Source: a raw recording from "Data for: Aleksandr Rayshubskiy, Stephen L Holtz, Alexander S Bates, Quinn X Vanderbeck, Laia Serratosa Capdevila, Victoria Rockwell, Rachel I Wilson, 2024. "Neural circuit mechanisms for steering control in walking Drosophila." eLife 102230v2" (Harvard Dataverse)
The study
The authors examine neural circuits that control steering in walking Drosophila. This part of the deposit is two-photon imaging of the central complex in living flies, inferred to be tethered on a ball: 177 trials from four experimental and four control flies.

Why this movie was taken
It is one control trial, not chosen for its content. File labels suggest GCaMP6f (brighter when calcium rises) in E-PG compass neurons and a transgene for the ATP-gated channel P2X2 without the P-EN1 driver; experimental flies would have P2X2 in P-EN1 neurons. Top: green is inferred GCaMP6f; magenta is the red detector, source unknown. Bottom: green dF/F of the same field, black-red-yellow-white for 0 to 1.9; baseline is each pixel's 20th percentile. There are 250 frames, 0.2421 s each, over 60.5 s. Inferred pump puffs (presumably ATP; dose and site unrecorded): 2.8, 15.6, 19.4, 26.6, 38.5, 49.2, 58.0 s. Each frame averages 3 volumes of 16 planes, so depths overlap. It is spatially smoothed without motion correction, so brain movement can also change dF/F. The neuropil is unnamed; orientation and scale are unknown; walking is not shown.

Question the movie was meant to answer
Without the P-EN1 driver, does the green signal change over the trial, where, and is any change related to the puffs?

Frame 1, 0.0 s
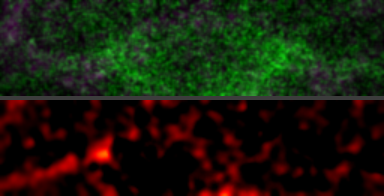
E-PG neurons, the fly's compass cells, presumably carry the GCaMP6f signal here. In other work, each E-PG samples a wedge of the ellipsoid body and sends axons to the protocerebral bridge and the gall (PMC5440168). Mutual excitation and broad inhibition confine activity to one "bump" in the ellipsoid body, copied into both halves of the bridge, whose position tracks heading. P-EN1 neurons read the bridge copy together with turning signals, then feed back to the ellipsoid body one step over, rotating the bump as the fly turns. ATP opening P2X2 in P-EN1 cells should force such a shift. Flies have no P2X receptors of their own (PMC3853471), so without the driver, puffs should not excite these cells directly; the control tests for leaky expression, mechanical effects and spontaneous bump movement.

Before the first puff, the labelled arbors form two brighter patches either side of a dimmer core, most likely the two flanks of the ellipsoid body seen obliquely. Calcium looks relatively raised at the outer edge of the dimmer patch, along a band running outward from it, and faintly at the neuropil's margin near the middle. The brighter patch shows little dF/F, so its brightness probably reflects dense labelling or high resting fluorescence. The brain sits displaced sideways at this moment, so the band is probably movement of a bright process rather than heading activity.

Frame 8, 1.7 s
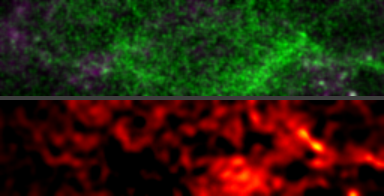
A subset of E-PG neurons probably fired a spontaneous burst, well before the first puff, so ATP cannot be the cause. Calcium at the neuropil margin near the middle, only weakly raised at first, climbed steeply by 0.5 s, peaked around 1.0 s and had fallen to less than half by 1.7 s. A thin process beyond the brighter patch and a strand running outward rose about 0.3-0.4 s later and are still raised, perhaps neurites of the same cells.

The rise and fall, above half its peak for just over a second, fits a brief spike burst read through GCaMP6f. The brain shifted during the first 0.7 s but then held nearly still while the patch peaked and faded, and the patch is far broader than the shift, which favours calcium over movement. The fine strands could partly be shifting focus. The opposite patch stayed dim throughout the burst, as expected if broad inhibition suppresses E-PG cells outside an active group.

The opposite-side band noted earlier vanished within one frame as the brain moved sideways, so it was probably movement rather than heading activity.

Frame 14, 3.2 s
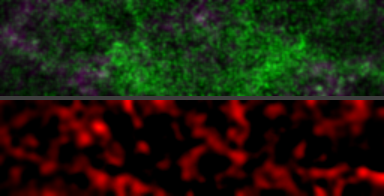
The E-PG burst ended before the puff, and E-PG calcium shows no clear rise in the first 0.4 s after it. The active patch at the neuropil margin was still raised at 1.9 s but near background by 2.4 s, as expected if the cells stopped firing and cleared calcium. Its last faint activity lay nearer the arc leading to the opposite patch, which recovered slightly from its very low level during the burst. This could be the tail of a heading bump moving that way, or release from inhibition, but no comparable patch took over. The thin process beyond the brighter patch faded more slowly, staying weakly raised through 2.9 s.

Between 2.9 and 3.2 s, just after the 2.8 s puff, the brain probably shifted. Small bodies visible in both channels moved toward the lower margin, one leaving the field, while the outward strand's dF/F moved the same way and the thin process vanished. Weak new dF/F along the opposite patch's lower margin therefore probably reflects displacement, not excitation. Puff pressure could have pushed the tissue, but one coincidence cannot exclude the fly's own movement.

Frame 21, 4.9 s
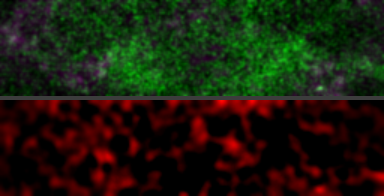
E-PG neurons still show no convincing calcium response about two seconds after the puff. The active patch that burst before it stays quiet, and neither labelled patch gains a sustained rise, as expected if these cells lack P2X2 and P-EN1 neurons are not being driven. Weak or brief responses could be lost in the flicker.

The brain instead probably moves back and forth. By 3.6 s the small body that had left at the lower margin re-enters, and its neighbours move inward with it. Raised dF/F switches from the lower to the upper margin of the brighter patch and along the outward strand. By 4.6 s the body is gone again and the raised band is back at the lower margin. The body's strong dF/F at 4.4 s is therefore probably displacement of a structure bright in both channels, not a cell firing. Because these shifts recur without new puffs, the fly's own movement now seems likelier than puff pressure for the earlier one.

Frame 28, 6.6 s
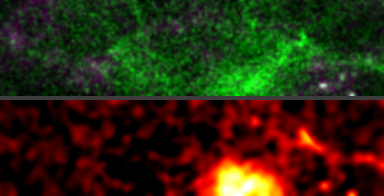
The E-PG cells feeding the patch at the neuropil margin probably fired again, more strongly than other labelled arbors. Their calcium stayed at background through 5.8 s, rose at 6.1 s and climbed steeply to near the top of the dF/F scale by 6.6 s. The thin process beyond the brighter patch lit up only in the last frame, as the outward strand strengthened. This repeats the place and order of the pre-puff burst, strengthening the guess that these neurites belong to the same or co-active cells.

The small bodies still shift in and out at the lower margin, but the patch grew steadily through those shifts, favouring calcium over movement. Onset came over three seconds after the puff, and a similar burst preceded it, so spontaneous firing is likelier than an ATP response. The opposite half stays quiet. A heading bump returning to this wedge is possible, but none was visible travelling between bursts; it could have lain outside the field.

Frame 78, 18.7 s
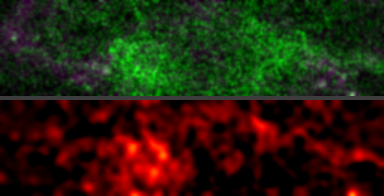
E-PG activity has moved along the arc from the neuropil margin into the opposite labelled patch, much as a heading bump would. The burst seen at 6.6 s held until about 7.5 s and was near background by 8.7 s, its last activity edging toward the opposite patch, which stayed weakly raised through most of 8-13 s. The margin cells fired again from 13.6 s, were near the top of the dF/F scale at 14.3-15.0 s and were already declining by 15.3 s, while the opposite patch fell to its lowest level. The thin process and outward strand lit up with them, so they probably belong to the same or co-active cells. From 15.5 s the peak travelled steadily across the intervening arc, reaching the opposite patch by about 17.2 s. It has flickered but persists, and raw GCaMP6f is brighter there too.

Activity following a curved band around a dimmer centre favours part of the ellipsoid body. The shift straddles the 15.6 s puff, but the margin burst was declining by then, and the fade at 7.7-8.5 s went the same way without a puff. A spontaneous move, perhaps from the fly turning, is therefore likelier than a puff effect. The opposite patch's lower dF/F could reflect a higher baseline rather than weaker firing, since these cells seem weakly active much of the time.

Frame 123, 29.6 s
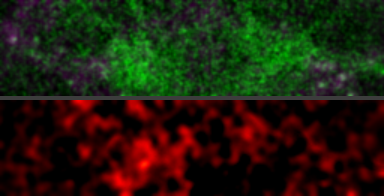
The margin E-PG cells burst twice in this interval, and activity then shifted weakly to the opposite patch. The opposite patch's activity faded from 19.4 s as the margin rose from 19.6 s, climbed steeply by 20.3 s and peaked near the top of the scale at 21.3 s. This followed the 19.4 s puff, but came after a gap from the previous burst similar to earlier gaps. The active region lay first toward the arc, then moved outward before fading toward the arc by 22.5-22.8 s. The opposite patch was only weakly and briefly raised from 23 to 25.5 s.

The margin cells fired again from 25.9 s and were strongly active by 26.2 s, before the 26.6 s puff, so ATP cannot have started this burst. Activity edged toward the opposite patch at 27.6 s, returned outward at lower strength by 28.3 s, and then collapsed by 29.1 s as the opposite patch rose modestly.

These shifts in both directions exceed the brain's measured movement, and fit a heading bump wandering along a partly imaged ellipsoid body, perhaps as the fly turns one way and then the other. In the quiet interval the bump may have been outside the field or weak. The 19.4 s puff could have triggered the first burst, but one burst before a puff and one after it favour spontaneous dynamics.

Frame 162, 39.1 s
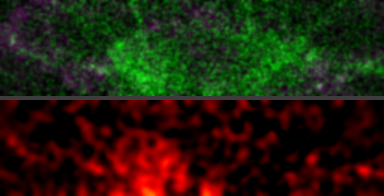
E-PG activity again occupied the margin patch, fell away, then rose in the opposite patch, this time soon after a puff. The opposite patch stayed weakly raised until about 32.7 s and dimmed as the margin cells burst from 33 s. The margin was near the top of the dF/F scale at 33.4-33.7 s, at half strength by 34.4 s and near background by 35.3 s, with its last activity lying outward, away from the arc. The process at the outer edge of the labelled arbor on that side lit up by about 34.1 s and outlasted the burst's peak, much as before. No puff had come for over six seconds, so this burst was spontaneous.

The opposite patch regained only its weak level until 38.4 s. It then rose from 38.5 s, at the puff, and by 39.1 s was about twice as strong and brighter in raw GCaMP6f. The brain shifted at 38.7 s, so movement may contribute. A rise there also followed the 15.6 s puff, but a travelling handoff was already under way then, and the 2.8, 19.4 and 26.6 s puffs gave no such rise at once. A mechanical or leaky-P2X2 effect is possible, but the link is inconsistent.

The weak activity in the opposite patch through both quiet gaps leaves room for a bump that stays partly in view, though a stronger part could lie outside the field.

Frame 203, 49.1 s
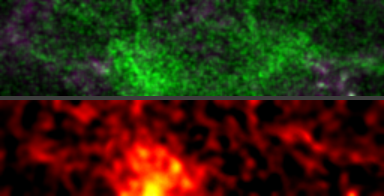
E-PG activity crossed between the two patches in both directions, as expected if inhibition lets one group of compass cells dominate while the heading bump moves. The opposite patch's rise after the 38.5 s puff gave way by 39.5 s to activity spread along the arc, and by 39.9 s the margin cells were near the top of the dF/F scale with the opposite patch dim. This was the strongest burst so far; the thin process and outer neurite lit with it. It faded in steps until about 43 s, its tail sliding back along the arc into the opposite patch, which stayed weakly to moderately active around 43-46 s.

The margin cells burst again from 46.7 s and held near the top of the scale until 48.2 s, with the outer neurite lit. Activity then swept continuously across the arc, and by 49.1 s the margin was near background while the opposite patch had its strongest rise yet, also bright in raw GCaMP6f.

The first burst began about one second after the 38.5 s puff, but the second came over eight seconds after it and was probably spontaneous. The sweep began about one second before the 49.2 s puff, which therefore cannot have caused it. This weakens my suggestion that puffs trigger the opposite patch. The fly's turning is a likelier cause, though walking is not shown.

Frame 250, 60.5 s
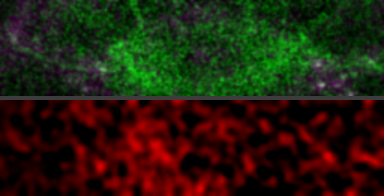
The E-PG activity moved from the margin cells to the opposite patch again, passing through the arc between them, which supports a heading bump shifting along a partly imaged ellipsoid body. The opposite patch's strong activity, already rising before the 49.2 s puff, had mostly faded by 50.1 s, and only weak activity remained there until the margin cells fired from 53.7 s. They peaked at the top of the dF/F scale at 54.2 s, with the outer neurite lit and the opposite patch dimmed below its usual level, consistent with mutual inhibition. By 55.4-55.9 s activity was weaker and centred nearer the arc, and raw GCaMP6f brightened along that stretch. It edged back at 56.4 s, then swept across to reach the opposite patch moderately by 57.4 s. The brief step back suggests that the bump can reverse, perhaps as the fly changes turning direction.

The move preceded the 58.0 s puff, after which the opposite patch flickered weakly and ended diffuse, without a new burst. Across the trial, E-PG calcium changed repeatedly without a consistent link to puffs, so spontaneous dynamics, probably linked to turning, explain it better than leaky P2X2, though weak effects remain possible.

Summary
In other work, E-PG compass cells use mutual excitation and broad inhibition to hold one activity bump that tracks heading. P-EN1 cells rotate it as the fly turns. GCaMP6f here probably shows part of that bump in a partly imaged ellipsoid body. The margin cells burst nine times at a nearly regular pace, starting near 0.4, 6.2, 13.7, 20.3, 26.1, 33.1, 39.7, 46.7 and 53.7 s, and most bursts stayed above half height for 1.5-3 s. While they fired, the opposite patch fell to its lowest level; between most bursts it was weakly active, with clear peaks near 17, 39, 49 and 57 s. Activity swept continuously along the arc from margin to opposite patch, most clearly from 15.5, 48.2 and 56.7 s, but also ran back from the opposite side into the margin near 19.6 and 39.5 s. A bump rocking to and fro therefore fits at least as well as one circling repeatedly, which could also be partly out of view. The brain also moved by small amounts, but bursts did not follow this movement.

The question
Answered for this trial, apart from small effects. Without the P-EN1 driver, green GCaMP6f changed strongly and repeatedly at the neuropil margin, and usually more weakly in the opposite patch. Neither changed consistently after puffs, which fell throughout the burst cycle. Bursts began before any puff (0.4 s) and half a second before the 26.6 s puff; the 2.8 s puff evoked no clear response, and the sweep at 48.2 s preceded the 49.2 s puff. Bursts followed the 19.4 and 38.5 s puffs by about a second, but near when the rhythm predicted them. In one trial from each of two experimental flies, by contrast, puffs were followed by a strongly repeatable shift in E-PG activity, which the same comparison did not find here. Another trial of this control fly gave an ambiguous hint of movement toward the margin after puffs, and a third gave none. With no record of walking or ATP delivery, a small leaky or mechanical effect cannot be excluded.

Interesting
1. The margin cells burst about every 6.6 s (gaps 5.7-7.5 s). The fly may have been swinging between two headings, turning steadily one way, following a visual scene, or expressing another behavioural rhythm. I am confident of the rhythm, but not its cause. Whole-ring imaging with ball rotation and scene position would test this.

2. Bursts varied in length: those starting near 26, 40 and 54 s had long tails, while those near 0.4 and 33 s were brief. Within several bursts the active region moved outward along the margin and then back toward the arc, and it stepped back at 56.4 s, so the bump probably pauses or reverses. Confidence is moderate. Tracking bump angle against turning speed, and aligning it to puffs across control and experimental trials, would show whether puffs shift its phase.

3. An outer neurite lit up with most margin bursts, usually 0.3-0.5 s after them. It may belong to the same E-PG cells, perhaps the branch that E-PG neurons send to the gall (PMC5440168). Confidence is moderate for shared timing, low for identity, because its signal also follows brain movement. Motion-corrected imaging by depth and sparse labelling could trace it.

